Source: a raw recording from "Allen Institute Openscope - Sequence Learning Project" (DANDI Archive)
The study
Head-fixed mice on a running wheel passively watch three 2 s greyscale natural movie clips (A, B, C) while two-photon imaging covers four visual cortical areas at two depths each. Random-order sessions precede and follow training with fixed A-B-C order, to ask whether cortical neurons come to predict a learned sequence and whether this is common to several areas.

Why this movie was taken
It is one recording of many, not chosen for its content, and may be uneventful. Training session, repeats 330-340 of 500, 33 min in, with 2 earlier training sessions on record. Awake male mouse 684475, 107 days, Cux2-CreERT2;Camk2a-tTA;Ai93(TITL-GCaMP6f); anteromedial visual cortex (AM), 170 um deep. GCaMP6f in upper-layer excitatory neurons brightens when a cell fires. Left: fluorescence. Right: same field as dF/F against each pixel's median in this clip, 0% (black) to +23% (white), more smoothed; flickering speckle is noise. One imaging plane; 1.2 µm pixels. 142 frames, 0-59.26 s, about 0.42 s apart, each averaging 4 raw frames, so brief events are blurred. Clips run back to back: A starts at -1.3, 4.7, 10.8 s and about every 6 s to 58.8 s; B follows 2 s and C 4 s after each A. Running speed is 0 cm/s, except 1 at 27-30 s. Motion-corrected by the authors; border cropped; the picture may be rotated or mirrored.

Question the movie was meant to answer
Does activity of AM neurons vary with the clips or their position in the repeated sequence, and if so, which cells and when?

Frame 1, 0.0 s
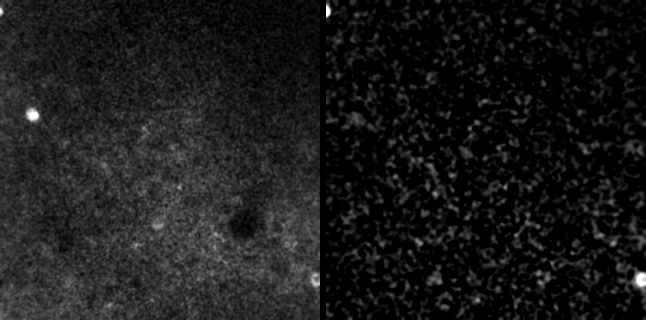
Layer 2/3 excitatory neurons in AM, a higher visual area, receive input from primary visual cortex and other cortical and thalamic sources, and pass it on through local and long-range axons. When one of these cells spikes, calcium enters through voltage-gated channels and binds GCaMP6f. The signal rises quickly but takes several hundred milliseconds to decay, so it reports bursts better than single spikes. The experiment asks whether particular cells follow clip content, or whether a learned A-B-C order adds signals tied to sequence position. Those could be predictive, though a fixed order alone cannot separate them from plain clip preference.

The mouse is stationary, about 1.3 s into clip A, and the population is mostly quiet. Two cells cut by the field's borders are well above their own medians: a ring-shaped soma at the lower right edge, its nucleus apparently free of indicator, and another at the upper left corner. Both have probably fired recently, but one moment cannot link them to A. The brightest whole soma, near the left edge, shows no comparable dF/F rise, so its brightness is sustained, perhaps from high expression or indicator filling the nucleus. Diffuse neuropil surrounds a dark round gap, probably a blood vessel.

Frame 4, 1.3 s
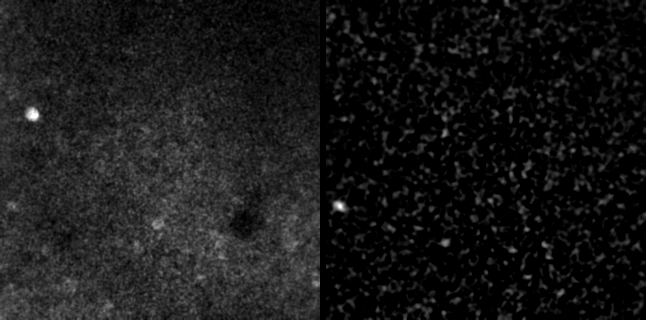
As the sequence passes from clip A to clip B at about 0.7 s, activity moves between single cells while the rest of the population stays quiet. The two border cells stop signalling: the lower right cell is near its median by 0.4 s and the corner cell fades by 0.8 s, both before or around the switch. Both probably stopped bursting, letting pumps and exchangers clear calcium and GCaMP6f release it. The lower right cell falls faster, mostly within one frame. The tissue shows no measurable sideways movement, so its burst was probably shorter or ended earlier.

A different small soma near the left edge, below the persistently bright one, is at background at 0.8 s and clearly raised at 1.3 s, about 0.6 s into B. It probably fired a short burst. The timing fits a response to early B, but spontaneous firing would look the same; recurrence near 7.3 and 13.4 s would favour B. The persistently bright soma still shows no clear rise.

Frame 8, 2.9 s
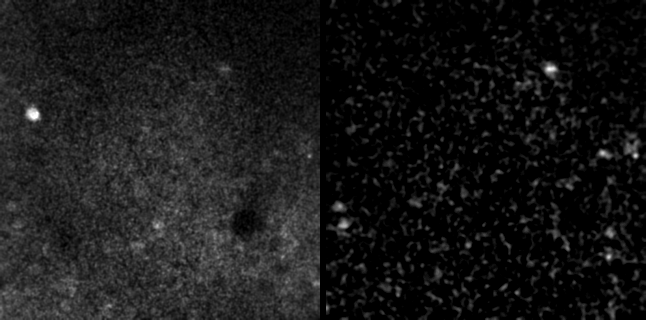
Layer 2/3 activity stays sparse through the rest of clip B, but it passes to new cells and involves several by the start of C (2.7 s). The strongest is a neuron in the upper part of the field. It begins to brighten at 2.1 s, about 1.4 s into B, peaks at 2.5 s and is fading by 2.9 s, as expected for a short burst. At the peak a thin branch from the soma also rises and then fades. This is probably a dendrite in the imaging plane, with spikes propagating back into it and opening calcium channels, although a neighbour's crossing process is possible. The burst could reflect late B content, anticipation of C or spontaneous firing; recurrence near 8.6 and 14.6 s would tie it to the sequence.

A second soma in the upper left corner, about 10 µm inside the one active in A, signals at 1.7-2.1 s, 1.0-1.4 s into B. The A-active corner cell stays at baseline, so the two neighbours appear to follow different clips. The left-edge soma fades, then rises weakly with a neighbour at 2.9 s. A small right-edge cluster is already faint at 2.5 s, so C did not start it.

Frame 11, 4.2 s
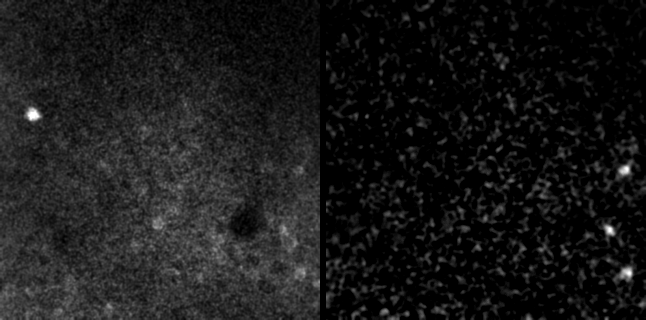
Activity in layer 2/3 moves to a different set of cells during clip C, while most of the population stays quiet. The upper cell that burst late in B keeps fading and is gone by 3.8 s, a decay consistent with calcium clearance after its burst; the left-edge pair and right-edge cluster also fall away.

At 3.8 s, about 1.1 s into C, two other somata brighten within one frame: one to the left of that upper cell, nearly gone by 4.2 s, and one at the lower right that stays high. The first probably fired a brief burst, the second a longer or stronger one. By 4.2 s, a right-edge cell and one beside the vessel join it. The vessel-side cell had been weakly raised at 3.4 s, so it may have fired twice during C.

Mid-C content could drive these cells, but one pass cannot exclude chance; recurrence near 9.9-10.3 and 15.9-16.3 s would favour C or its sequence position.

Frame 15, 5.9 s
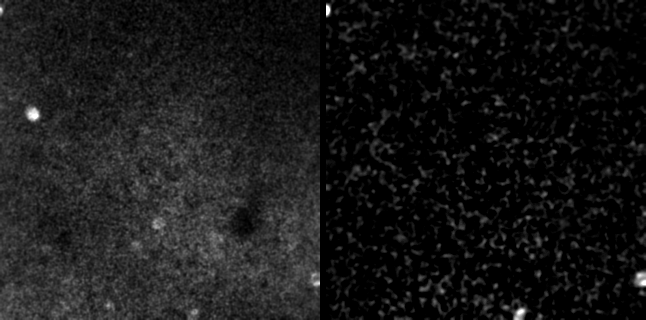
Two layer 2/3 neurons that were active in the first clip A signal again at nearly the same point of the next A, the first recurrence tied to clip phase. The lower right ring-shaped cell is faint at 5.5 s and strong at 5.9 s, about 1.2 s into A, when the upper left corner cell also appears; both were raised at 0.0 s, 1.3 s into the previous A. A simple sideways tissue shift would not readily bring in cells at opposite borders. The corner cell was silent through B and C, so A-driven firing is plausible, but two passes can coincide by chance; a third rise near 12.0 s would strengthen the case. A cell at the bottom edge also lights at 5.9 s.

Around the C-to-A switch (4.7 s), a central neuron brightens sharply at 4.6 s and is gone by 5.5 s, a short burst. Its signal is already high in the frame that spans the switch, so firing probably began in late C, driven by C content, anticipation or chance; averaging leaves a fast response to A possible. A small neighbour and an upper left soma signal only at 5.0 s, 0.3 s into A. The right-edge cell lasts from C into early A, then fades.

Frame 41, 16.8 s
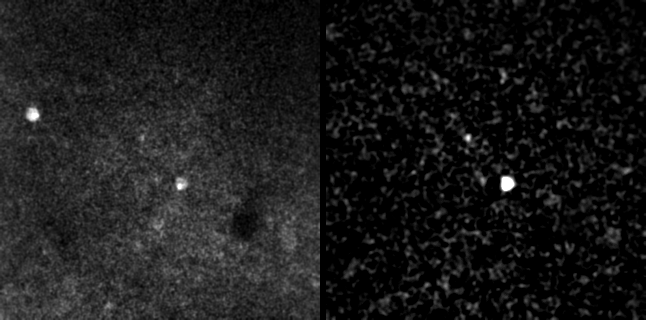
Layer 2/3 cells now take repeated turns: over the next two sequences, many that signalled in the first pass return at nearly the same clip phase. The central neuron is strong at 10.5-10.9 and 16.8 s, both at the C-to-A switch, and near baseline at 11.8 and 16.0 s. At 10.5 s it leads the switch; visual latency then places its spikes in late C. Late C content or anticipation of A would both fit.

The corner cell signals in A for the third time running (12.2 s), and the bottom-edge cell repeats in early A (11.3-12.2 s), but the ring-shaped cell is absent, so its link to A weakens. In B, the left-edge soma lights early (7.1 and 13.4 s), the second corner soma follows (7.6-8.0 and 13.9 s), and the upper-field cell comes late (weakly at 8.4 s, then 14.3-14.7 s), all close to the predicted phases. In C, the vessel-side cell returns at 10.1-10.5 s and weakly at 15.6-16.4 s, while the two somata that brightened in mid-C barely respond. Recurrence of this many cells in one order argues for stimulus or sequence drive, with gain varying from pass to pass.

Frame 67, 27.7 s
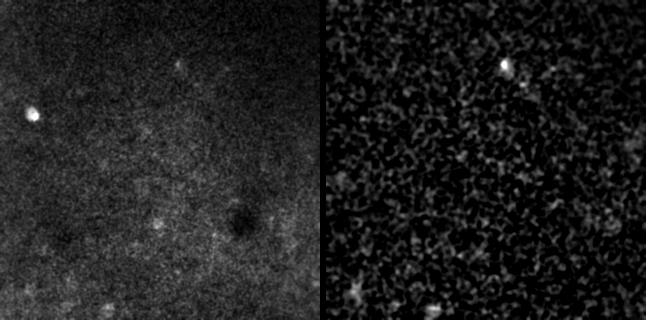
The central neuron repeats its burst at the end of the sequence, a fourth pass with the same timing: strong at 22.7-23.1 s, at baseline at 21.9 s and nearly gone by 23.5 s. Firing probably begins in late C, driven by that content or by anticipation of A. Its small neighbour and the upper left soma rise only at 23.1 s, 0.3 s into A, a later phase that fits a response to A.

The corner cell signals at 18.1 and 24.0 s, 1.2-1.3 s into A, so it has answered five A showings in a row. The bottom-edge cell also lights in early A at 17.2-18.1 s. The lower right ring-shaped cell joins at 24.0 s but is also raised in B at 18.9 and 20.2-20.6 s, so it is not selective for A. The B cells respond more weakly than before: the second corner soma at 19.8 and 25.6 s, the left-edge soma only at 25.2 s, and the late-B cell faintly at 20.6 s and better at 26.5 s. Their timing holds while their gain drops.

A small right-edge structure, perhaps a process or a grazed soma, lights from late B into early C (26.1-26.9 s). By 27.7 s, an upper-field cell and two cells near the lower edge are raised. Slow running has just begun, so arousal could contribute.

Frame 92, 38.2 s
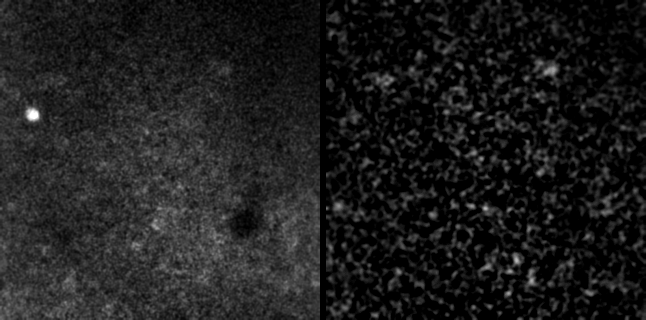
Layer 2/3 keeps handing activity along the same chain of cells, and responses grow around the brief slow run. The central neuron bursts at 28.6-29.0 and 34.5-34.9 s, its fifth and sixth passes, joined in late C by a cell on the left border. Its neighbour and the upper left soma follow at 29.0 and 34.9 s, just after A begins, and the corner cell at 29.8-30.3 and 36.1 s keeps its place 1.0-1.5 s into A.

The left-edge soma is strong for over a second from 30.7 s and again from 36.6 s. Both rises appear at or just before the A-to-B switch, so firing may begin in late A. The second corner soma follows at 31.5-31.9 and 37.4 s, then the late-B cell at 32.4 and 38.2 s. The upper-field C cell is active at 27.7 s and again at 33.6-34.0 s with the mouse stationary, so running is not required. A new cell by the vessel lights at 33.6 s, just after the earlier vessel-side cell (33.2 s).

Several cells also fire without a clear match in earlier passes, such as a lower right pair near 30.3 s, and the neuropil rises slightly at 30-33 s. Arousal outlasting the run could raise gain, but slow spontaneous fluctuation would look the same.

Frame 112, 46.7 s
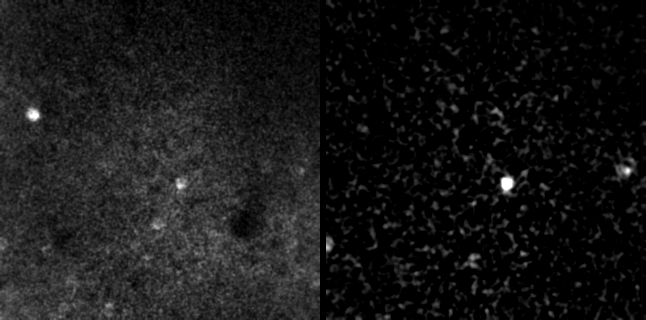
The central layer 2/3 neuron stays locked to the end of the sequence, with its seventh and eighth bursts at 40.8-41.2 and 46.7 s, each at or just before A begins. It is at baseline at 41.6 and 45.8 s, and its only other hint is a weaker signal near the A-to-B switch (42.9 s). The animal is still, so running does not explain this regularity. Late C drive and anticipation of A remain inseparable. The small neighbour, the upper left soma and a structure on the right border signal together at 41.2 s, 0.4 s into A, and the corner cell follows at 42.0 s, as in every A so far.

At the B-to-C switch, 38.7 s, the late-B cell is joined by a lower-field cell and a small right-side cell, which are strongest as B gives way to C. The same three return, more weakly on the whole, at 44.1-45.0 s. The upper-field C cell and the newer vessel-side cell signal again at 39.5-39.9 s. The left-edge soma fires briefly at 43.3 s, 0.5 s into B, while a different left-edge cell signals in C at 45.4 s and is gone by 45.8 s. A right-edge cell spans late C and early A (40.3-41.6 and from 46.2 s), recalling its activity near 4 s, but also rises in B at 43.7 s and is less selective.

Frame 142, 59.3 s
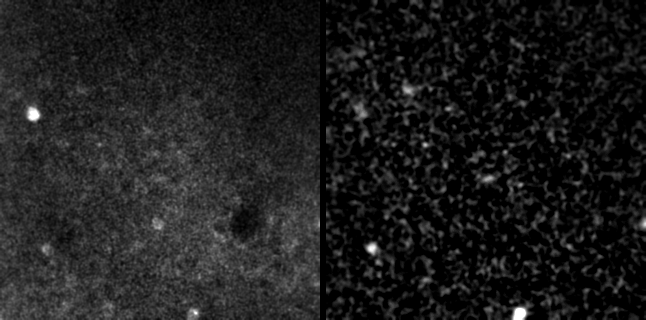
The end-of-sequence response survives while the cells of B and C drop away. The central neuron bursts at 52.5-53.4 and 58.8 s, its ninth and tenth C-to-A switches, and is at or near baseline at 58.4 and 59.3 s. Its neighbour, the upper left soma and the right-border structure follow in early A at 47.1, 53.0-53.4 and 59.3 s, a recurring early-A group. The corner cell, weak at 47.9-48.3 s and clear at 53.8-54.2 s, has now signalled in all ten A showings sampled at its phase.

A lower-field cell fires strongly for over a second from the start of B (48.8-50.0 s), without a match at that strength in earlier B showings, so spontaneous firing is likely. The late-B cell is weakly raised at 50.4-50.9 s, and the older vessel-side cell returns in C at 51.3 s. In the last sequence, from 55 to 58 s, the left-edge, second corner, late-B and C cells are all quiet. The central neuron still bursts at the end, so a uniform loss of visual drive is unlikely; adaptation or an attentional lapse affecting weaker inputs could contribute.

At 59.3 s, 0.5 s into A, the bottom-edge cell is strong again, and a left-edge cell lights that is not the A-to-B soma. Prediction and clip preference remain inseparable within this fixed order.

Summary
Layer 2/3 excitatory neurons in AM take visual and local cortical input and pass it on as brief bursts, reported by GCaMP6f signals that usually fade within about a second. At any moment only a few cells were active, but they fired in a repeating order. The central neuron burst at all ten C-to-A switches from 4.6 to 58.8 s. A small neighbour and an upper left soma followed just after A began, and the upper left corner cell signalled 1.0-1.5 s into all ten A showings sampled there. Around the A-to-B switch and early B came a left-edge soma and a second corner soma (each 7 of 10), then a late-B cell (8 of 10) and a vessel-side cell in C (7 of 10), all with variable strength. Many of the B and C cells were strongest around 30-39 s, after slight running, and most were silent in the last sequence.

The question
Yes: activity varied with sequence phase in many cells. Of the 60 most active spots, about 20 were phase-locked more strongly than when each cycle's timing was shuffled; under one was expected by chance. Sparse, precisely timed episodes with unstable gain, here from pass to pass, are also known from V1 across weeks (PMC8397750). Fixed order alone cannot separate clip content from position. A random-order recording of the same field a day later helps. The cell at the central neuron's place fired late in five of six C showings, although B, grey or C came next; the showing it missed was followed by A. The neighbour, upper left soma and right-border structure each responded in nine of eleven A showings, including some after grey or B. Clip content is the simplest explanation. A learned expectation triggered by C itself is not excluded; random order before training would test it.

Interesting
1. The central neuron and the A corner cell are the most reliable. Strong, selective visual input could explain this, or training could have strengthened it. A cell at the central place already signalled at most C-to-A switches in this mouse's first training session, which favours input present early, but that plane differs slightly and my confidence is moderate. Tracking cells from before training would decide.

2. The small structure beside the central neuron looked like a follower in a local chain, or that neuron's own dendrite. The random-order session argues against both: it responds to A without the central neuron firing. It is probably a separate soma grazed by the plane. Imaging in depth would confirm this.

3. The brightest soma showed no clear dF/F rise here. It brightened strongly, with processes, near 47 s in the first training session, so it could signal at least then. It may be silent to these clips now, or its indicator, possibly filling the nucleus, may have become less responsive. Targeted recording would distinguish these.

